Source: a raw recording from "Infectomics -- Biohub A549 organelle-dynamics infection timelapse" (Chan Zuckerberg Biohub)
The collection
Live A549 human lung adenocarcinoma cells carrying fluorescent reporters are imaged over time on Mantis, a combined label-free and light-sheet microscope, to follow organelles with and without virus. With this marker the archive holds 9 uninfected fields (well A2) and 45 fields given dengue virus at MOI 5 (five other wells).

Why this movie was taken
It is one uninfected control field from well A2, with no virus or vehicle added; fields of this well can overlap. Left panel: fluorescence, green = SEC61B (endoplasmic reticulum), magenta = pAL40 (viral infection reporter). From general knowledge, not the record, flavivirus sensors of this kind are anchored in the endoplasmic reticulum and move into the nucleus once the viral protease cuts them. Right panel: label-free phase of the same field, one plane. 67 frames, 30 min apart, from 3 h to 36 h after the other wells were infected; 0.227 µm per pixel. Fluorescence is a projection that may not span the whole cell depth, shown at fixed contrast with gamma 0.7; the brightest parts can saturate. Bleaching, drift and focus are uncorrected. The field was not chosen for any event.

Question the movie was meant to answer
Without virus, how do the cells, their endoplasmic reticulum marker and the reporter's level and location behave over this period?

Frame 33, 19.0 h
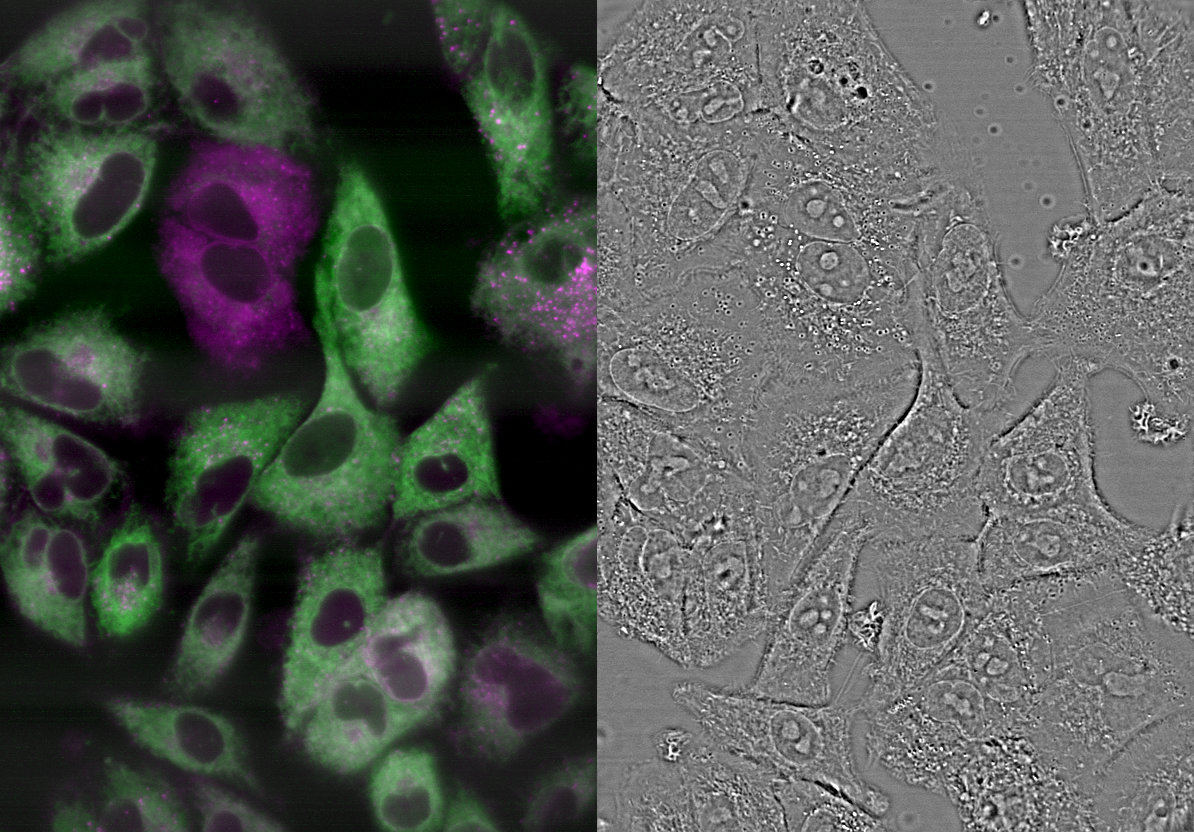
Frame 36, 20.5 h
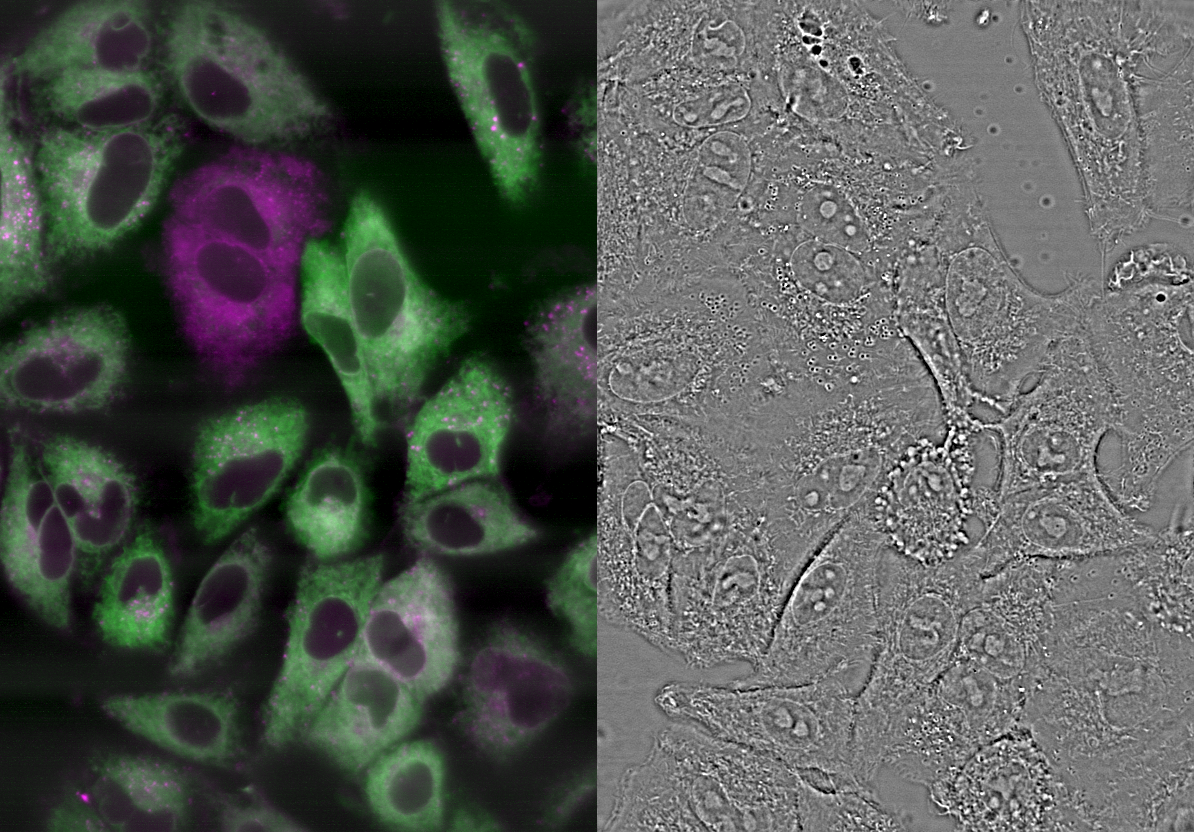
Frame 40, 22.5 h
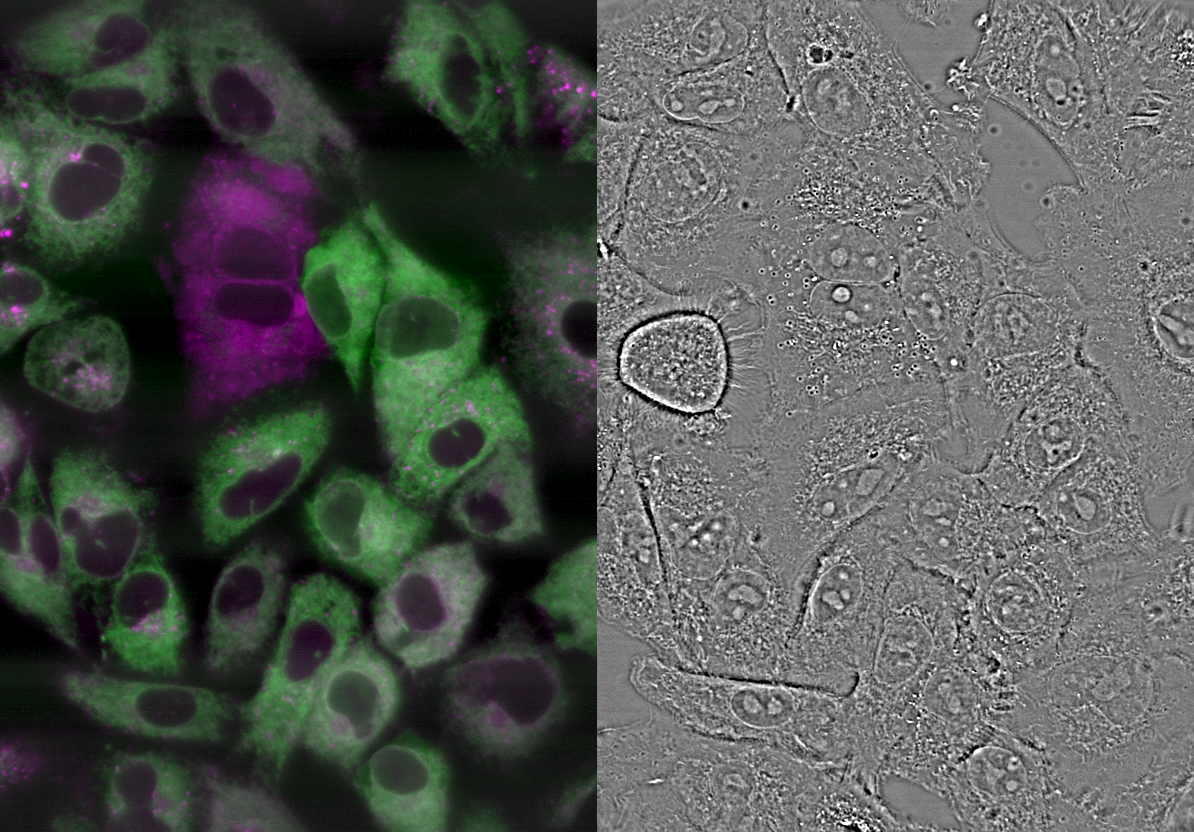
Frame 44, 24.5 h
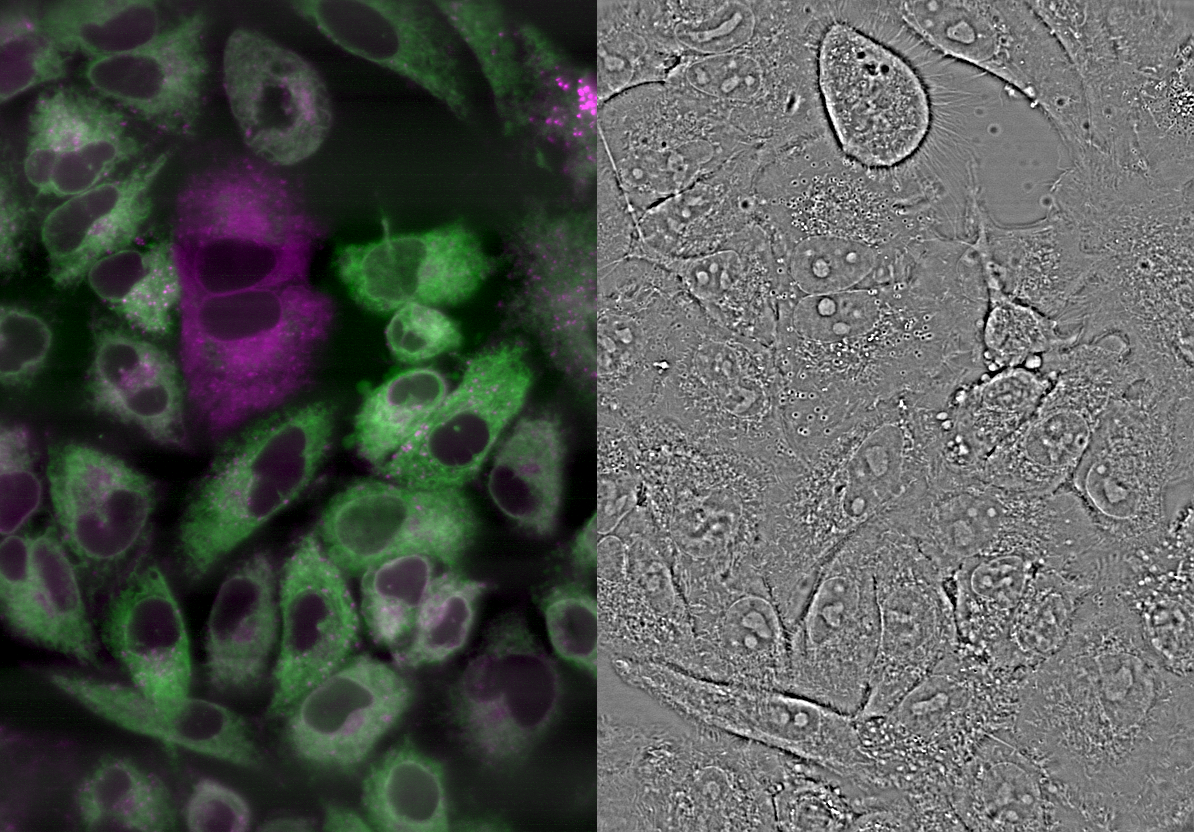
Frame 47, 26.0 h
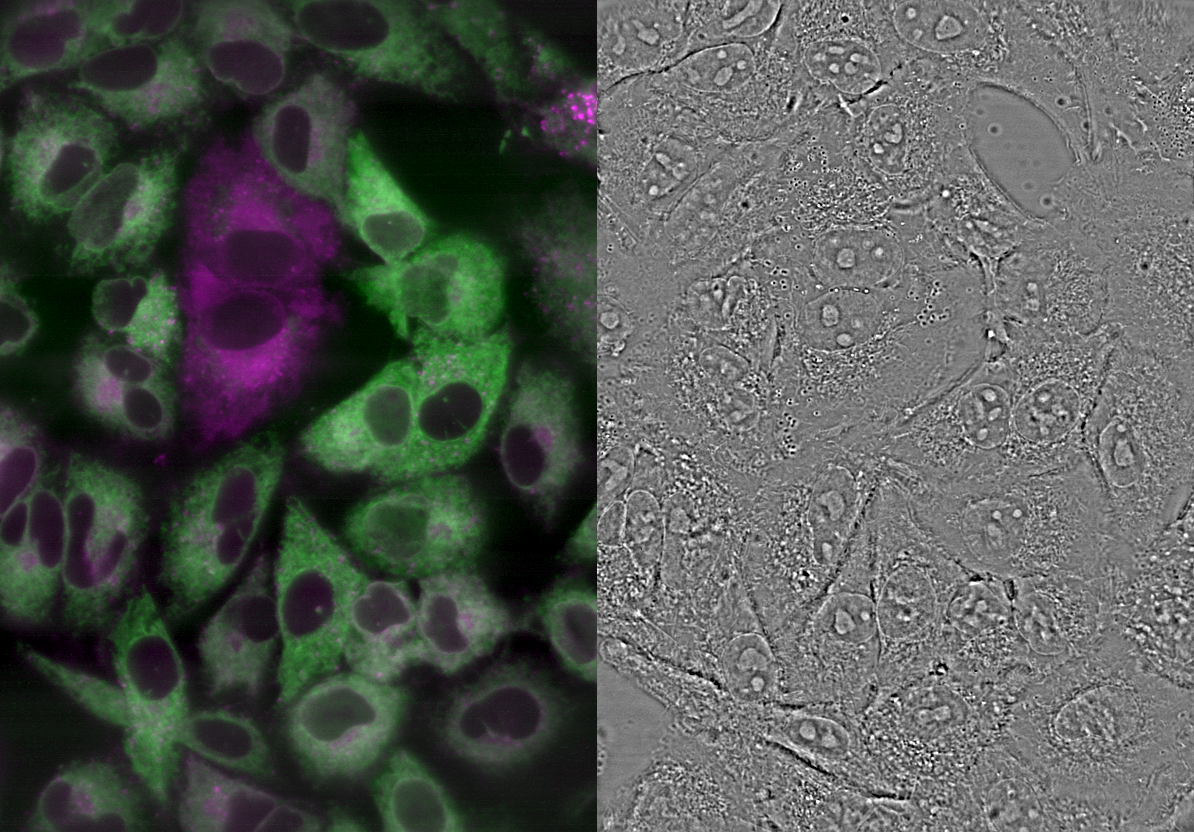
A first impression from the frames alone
A mother's retained process may bias one daughter to migrate while the other blebs in place. Seen: at 19.5 h a mitotic cell keeps an ER-filled, bulb-tipped process reaching its sister. By 20.5 h the upper daughter occupies that track while the lower stays compact and blebbing. In the second division, at 24.5 h, a strand crosses the neighbour; the upper daughter is across it by 25.5 h, while the lower settles nearby. Beyond the notes' track idea, both cases show the same pairing of a mobile daughter beside the process and a resting daughter away from it. Only two related divisions support this.

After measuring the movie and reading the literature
Daughter cells refill their mother's leftover arm
In two neighbouring lung cancer cells that divided without fully pulling in a long arm (2 of 2 in this region), the daughter on that side quickly moved to where the arm's tip had been; 1 of 2 weaker cases elsewhere went the other way, and whether the arm causes the move was not tested.

What cannot be settled comes first: cause and mechanism need cutting of the process or adhesion imaging, neither possible here, and the wider sample contains a counterexample. The claim is therefore limited to two neighbouring divisions.

Both cells keep an arm through mitosis (2 of 2). In the first it is a thin ER-filled stalk with a bulb on the neighbouring cell. In the second the body looks compact in fluorescence, but phase shows a fine stalk with an ER-positive bulb, half an hour earlier than the first reader noted. Appearing in projected fluorescence and single-plane phase, these are not projection or excerpting products, although projection hides whether the arm lies above or below the neighbour.

The daughter on the arm's side goes farther, mainly in one step of about 21 µm. It comes to rest close to the old bulb: 34.4 of 37.3 µm and 35.5 of 36.1 µm, within 3 degrees of its direction. The difference between sisters, 20.6 and 23.6 µm, exceeds that in all 9 divisions without a process that I measured (median 1.9, maximum 16.4 µm). So the asymmetry is real, and its size matches the arm's length.

Sustained migration is not shown. After arrival the first upper daughter moves less than its sister for 1.5 h (4.7 against 9.3 µm). Against my reading, upper daughters then move more again in both divisions (15.1 against 3.7 µm, and 10.1 against 2.2 µm).

Elsewhere, two further processes were scored, both in one uninfected field. One agrees weakly (13.7 against 8.5 µm) and one opposes (8.7 on the tail side against 16.3 µm). Two tapered mothers that rounded fully point the same way, but within the control range. One control without a process also had a large difference.

The blebbing half holds in 1 of 2: it is biased to the lower daughter in the first division, but 10 against 18 then 11 against 9 in the second.

The best reading is that a daughter refills the part of its mother's outline left beside it. This is inferred. Respreading along retraction fibres into the mother's footprint is published (PMC7614879), and retained processes with unequal daughters are described in elongated endothelial and neural crest cells (PMC7619237). The record reports none of this. What is left as new is a modest A549 example with ER visible in the arm.

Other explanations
1. Lasting motility bias (about 12%). For: upper moves more late in both divisions (15.1 vs 3.7 µm, f40-42; 10.1 vs 2.2 µm, f48-50). Against: the main displacement is one step ending near the old bulb, then a pause; over f37-40 in division 1 the lower moved more. In process or tail cases, 3 of 4 near-side daughters moved more but only 2 of 4 beyond controls.
2. Geometry or free space, with the process only a marker (about 8%). For: one control without a process also had a large difference (16.4 µm). Not separable without perturbation.
3. Blebbing marks the resting daughter (low). Against: clear in 1 of 2 here; both daughters bleb in several other divisions by eye.
4. Projection or excerpting artefact (under 2%): the stalks are in projected fluorescence and in single-plane phase. Projection does hide whether the arm lies over or under the neighbour, and may hide processes in the controls.

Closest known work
Nearest: PMC7619237 (opened), Lovegrove et al. 2025. Same: elongated cells fail to retract processes in mitosis ('isomorphic' division), with leader and follower daughters; daughter nuclear displacement measured in vivo. Differs: zebrafish endothelial and neural crest cells and micropatterned human cells; outcome tied to size and VEGFR/pERK inheritance; untreated human endothelial cells in 2D rounded.
PMC7614879 (opened by keyword passages), Ganguli et al. 2023. Same: daughters respread along retraction fibres into the mother's footprint, citing earlier work. Differs: MCF10A with inducible Ras, thin fibres.
PMC4910015, PMC7521479 (not opened): adhesion geometry or retraction fibres and spindle axis. PMC9214262 (not opened): neural crest identity and asymmetric division.
Left as new: 2 A549 examples in flat culture with ER visible in the arm, and the near daughter's travel matching the arm's length.

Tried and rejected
Automatic nuclear tracking jumped between cells; hand-seeded centroids replaced it, and raw seeds gave similar differences. Mitosis detection was too permissive, then duplicated, then de-duplicated; recall is unknown, so no frequency is claimed. The 9 controls were picked for clear nuclei, not at random. Larger panels were not displayed (picture limit), so other-movie processes rest on small montages. In case C the process may partly belong to a neighbour, and its 22.5 µm at f9 had fallen to 13.7 by f11. Bleb counts include texture and neighbours.

